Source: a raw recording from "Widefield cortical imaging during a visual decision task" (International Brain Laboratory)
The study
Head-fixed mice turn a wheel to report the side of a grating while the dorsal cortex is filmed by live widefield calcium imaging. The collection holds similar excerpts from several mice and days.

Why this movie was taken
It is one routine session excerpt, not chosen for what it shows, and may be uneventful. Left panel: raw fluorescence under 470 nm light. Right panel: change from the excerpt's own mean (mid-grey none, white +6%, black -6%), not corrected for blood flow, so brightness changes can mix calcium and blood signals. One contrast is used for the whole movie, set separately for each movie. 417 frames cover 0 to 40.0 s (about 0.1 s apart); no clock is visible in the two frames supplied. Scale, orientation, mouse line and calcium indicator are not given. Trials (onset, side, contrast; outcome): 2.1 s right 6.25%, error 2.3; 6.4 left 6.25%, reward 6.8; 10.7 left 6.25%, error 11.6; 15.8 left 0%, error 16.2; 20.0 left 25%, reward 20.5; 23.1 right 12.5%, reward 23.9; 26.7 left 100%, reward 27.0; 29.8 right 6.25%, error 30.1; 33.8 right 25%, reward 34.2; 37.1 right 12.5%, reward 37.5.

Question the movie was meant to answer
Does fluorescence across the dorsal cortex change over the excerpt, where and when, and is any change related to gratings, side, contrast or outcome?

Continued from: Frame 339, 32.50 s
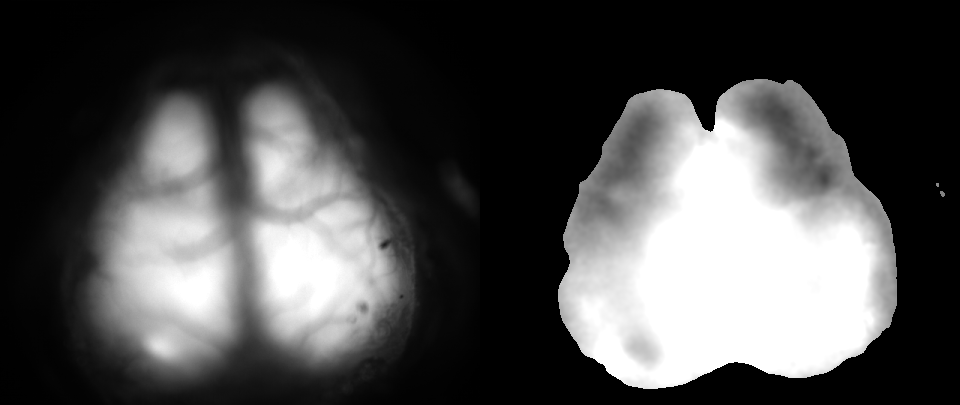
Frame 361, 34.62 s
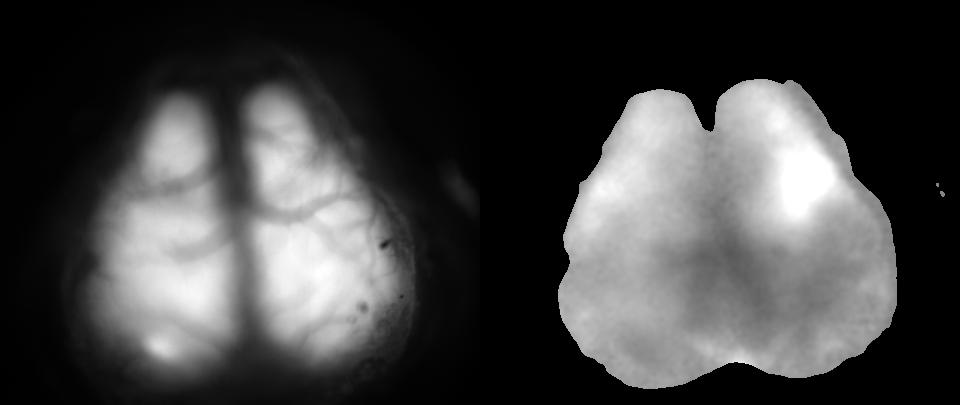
Retrosplenial and adjoining medial cortex probably sustains its synchronised activation for about 1.2 s more, then falls as sensorimotor cortex takes over. Paired lobes flanking a darker sinus are already distinct at 32.60 s and again at 32.98 and 33.46 s, strengthening the calcium reading of 32.50 s. In between, single-frame pulses (33.27-33.37, 33.56 s) light the sinus and most posterior cortex together, so venous blood or scattered light adds to the sustained rise. Medial cortex stays about 4-10% above its mean until 33.75 s.

Anterolateral cortex climbs meanwhile and passes +6% on both sides by 33.75 s, just before the right 25% grating, so it cannot be a response to it; preparation or movement is likelier. By 33.94 s medial cortex has dropped and the sinus and joining vein are dark. Sensorimotor cortex reaches about 10% on both sides by 34.23 s, too close to the 34.2 s reward to be its effect. Around this right report the two central areas stay equal, unlike the one-sided left reports. By 34.62 s one anterolateral focus persists, perhaps with licking or limb movement, in the hemisphere active at 27.12 s.

Visual cortex shows no clear one-sided rise. The posterior patch opposite the grating gains about 2% by 34.13 s while the other falls, but the collapsing broad activation makes this too ambiguous to count.

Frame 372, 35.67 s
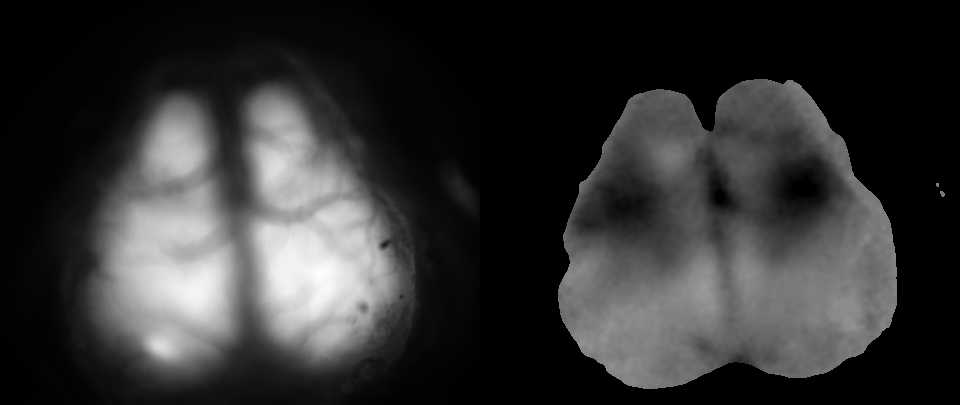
Sensorimotor cortex probably ends its movement-related activity and settles into the quiet state again, after a brief silence in retrosplenial and neighbouring medial cortex. At 34.81 s the one-sided anterolateral focus is still as strong and large as before and both frontolateral cortices are still active, perhaps with continued licking or limb movement after reward; the focus then collapses within 0.2 s. Medial cortex dips briefly at 34.71 s, falls to about -6% on both sides at 35.00 s, and most of this low clears by 35.19 s. Blood inflow rarely reverses so fast, so synchronised loss of calcium is plausible, but the low also covers the sinus, so venous blood may contribute. The frontal sinus stays dark after the tissue recovers, suggesting a separate venous component.

Sensorimotor cortex passes near its mean by 35.19 s, then from 35.48 s forms paired anterolateral lows that reach about -6% by 35.67 s. They are similar on both sides despite the one-sided focus before them, favouring a shared settling state over simple rebound; delayed blood inflow may deepen them. The low follows reward by 1.5 s, as at 8.37 s.

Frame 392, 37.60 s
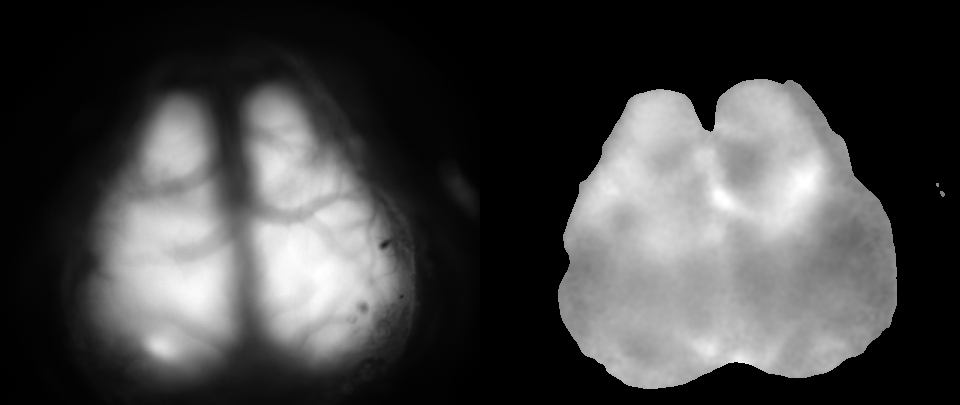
Sensorimotor cortex probably passes through one more quiet state, reactivates before the last grating, then joins a broad frontal surge around the reported choice. The paired lows deepen below -6% by 35.96 s and persist at 36.54 s; medial and retrosplenial cortex joins them abruptly at 36.15 s and partly recovers. A steadily dark frontal sinus implicates blood as well as falling calcium. By 36.63 s the lows have mostly lifted and the whole sinus has brightened, so which came first is unresolved.

At 36.92 s, just before the right 12.5% grating, weak anterolateral patches already suggest movement or preparation. At 37.31 s both sides are brighter and a central patch appears in the hemisphere opposite the 27.12 s focus, favouring calcium because the sinus is still below its mean. The central side thus differs between this right report and the left reports, as turn-side lateralisation predicts, though the lead is under 1%. Visual cortex shows no distinct one-sided response.

By 37.60 s, 0.1 s after reward, frontal and anterolateral cortex brightens bilaterally, probably with turning or licking. Part of the strongest rise follows the sinus and joining vein, so venous emptying contributes.

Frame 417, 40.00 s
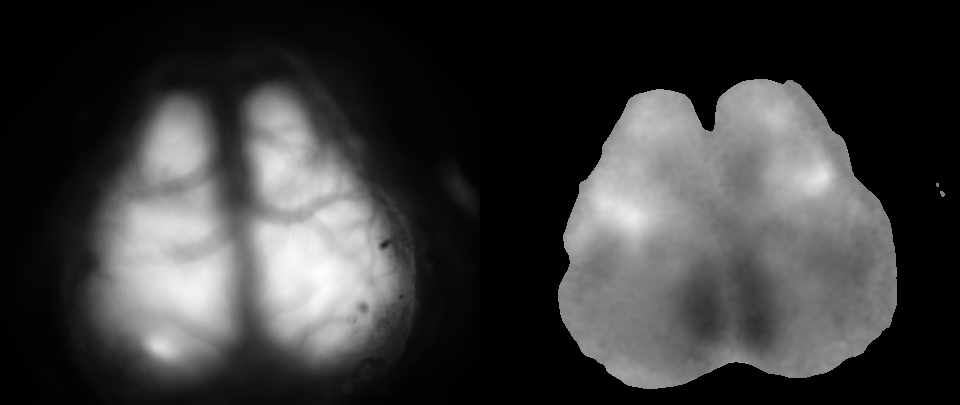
Sensorimotor cortex probably stays engaged after the last reward, while retrosplenial cortex falls quiet at the end. The frontal surge fades by 37.98 s, leaving paired central patches that strengthen by 38.37 s as the frontal sinus brightens; limb movement is likely. The whole sinus flashes at 38.85-38.94 s, and its frontal part then alternates between bright (39.13, 39.33 s) and dark (39.23, 39.42 s), the fast pulsation that accompanies active states throughout. Anterolateral foci follow on both sides by 39.62 s, perhaps from face or forelimb movement.

By 39.90 s, with those foci still bright, paired retrosplenial lows form in tissue beside a less dark sinus and persist at 40.00 s. This favours falling calcium, although no recovery is seen to weigh against blood inflow. Sensorimotor cortex shows no low 1-2.5 s after this reward, the only outcome of the ten without one; the 11.6 s error had only a weak, late one.

Across the excerpt, movement-like cycles dominate. Only the left 25% and 100% gratings gave candidate visual responses. Central sensorimotor cortex leaned to the hemisphere opposite the left side around all five left reports and never clearly around the five right reports.

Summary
The dorsal cortex carries shared state changes on which local movement-related and perhaps visual signals ride. Firing neurons admit calcium, which brightens the indicator; blood in tissue and vessels alters the same light. Over 40 s, sensorimotor cortex alternated between bilateral quiet, deepest near 17.8 s, and activation around choices (6.73, 27.12, 34.23 s) or between trials (9.52, 19.13 s), probably with limb or face movement. The midline sinus did not flash at a few discrete moments but flickered between frames, passing +6% about 40 times. The flicker was about five times weaker in quiet states, so it probably reflects breathing, pulse or movement in an active animal; its true rate lies too near the sampling limit to name. Vessels did not shift sideways. Retrosplenial and neighbouring medial cortex rose and dipped within tenths of a second, often as pairs beside the sinus (3.46, 27.50, 40.00 s), favouring synchronised calcium over slow blood inflow. The broadest rise began near 32.1 s, peaked for one frame at 32.50 s and held medial cortex high until 33.75 s. Behaviour was not shown, so movement remains inferred.

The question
The movie answers partly. Fluorescence clearly changes across the cortex, repeatedly and beyond ±6%, and many changes occur between trials. One-sided posterior patches after the left 25% (from 20.3 s) and left 100% (from 26.83 s) gratings are candidate visual responses: both begin before reward, in the hemisphere opposite the grating, a side confirmed by this mouse's other sessions. Turning overlaps them, a 0% trial also gave a one-sided posterior change, and right gratings gave no clear response, so contrast stays unresolved. Reported side does show: central cortex opposite the left side led by 1.6-4.4% around all five left reports and not at all around the five right reports, whereas anterolateral foci did not follow side. Two other sessions of this mouse show only a weaker, overlapping tendency. Sensorimotor lows followed nine of ten outcomes by 1-2.5 s, both errors and rewards, so they mark settling rather than outcome.

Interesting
First, retrosplenial dips came within 1 s of five of six rewards, but after all four errors the clear dip came later, at 1-2 s. Two other sessions also lack early dips after their four errors. Licking could explain this. Confidence is low to moderate, because such dips are common at any time. Lick records and many more errors would test it.

Second, cortical recovery sometimes precedes the sinus flash (4.62 before 5.19 s; 8.46 before 8.65 s; about 18.0 before 18.27 s; 28.75 before 29.13 s). Cortical activation may accompany a brace or stronger breathing that shifts blood. Confidence is low to moderate. Body video, interleaved violet illumination and faster sampling would test it.

Third, the rise at 32.1-33.75 s is very large. Aberrant discharges in some GCaMP mouse lines also exceed 10%, but they are brief flashes (PMC5604087); this one lasted about 1.6 s and grew in steps, which favours arousal or movement. Confidence is moderate from one event. Pupil video and local field potential recordings would distinguish these.

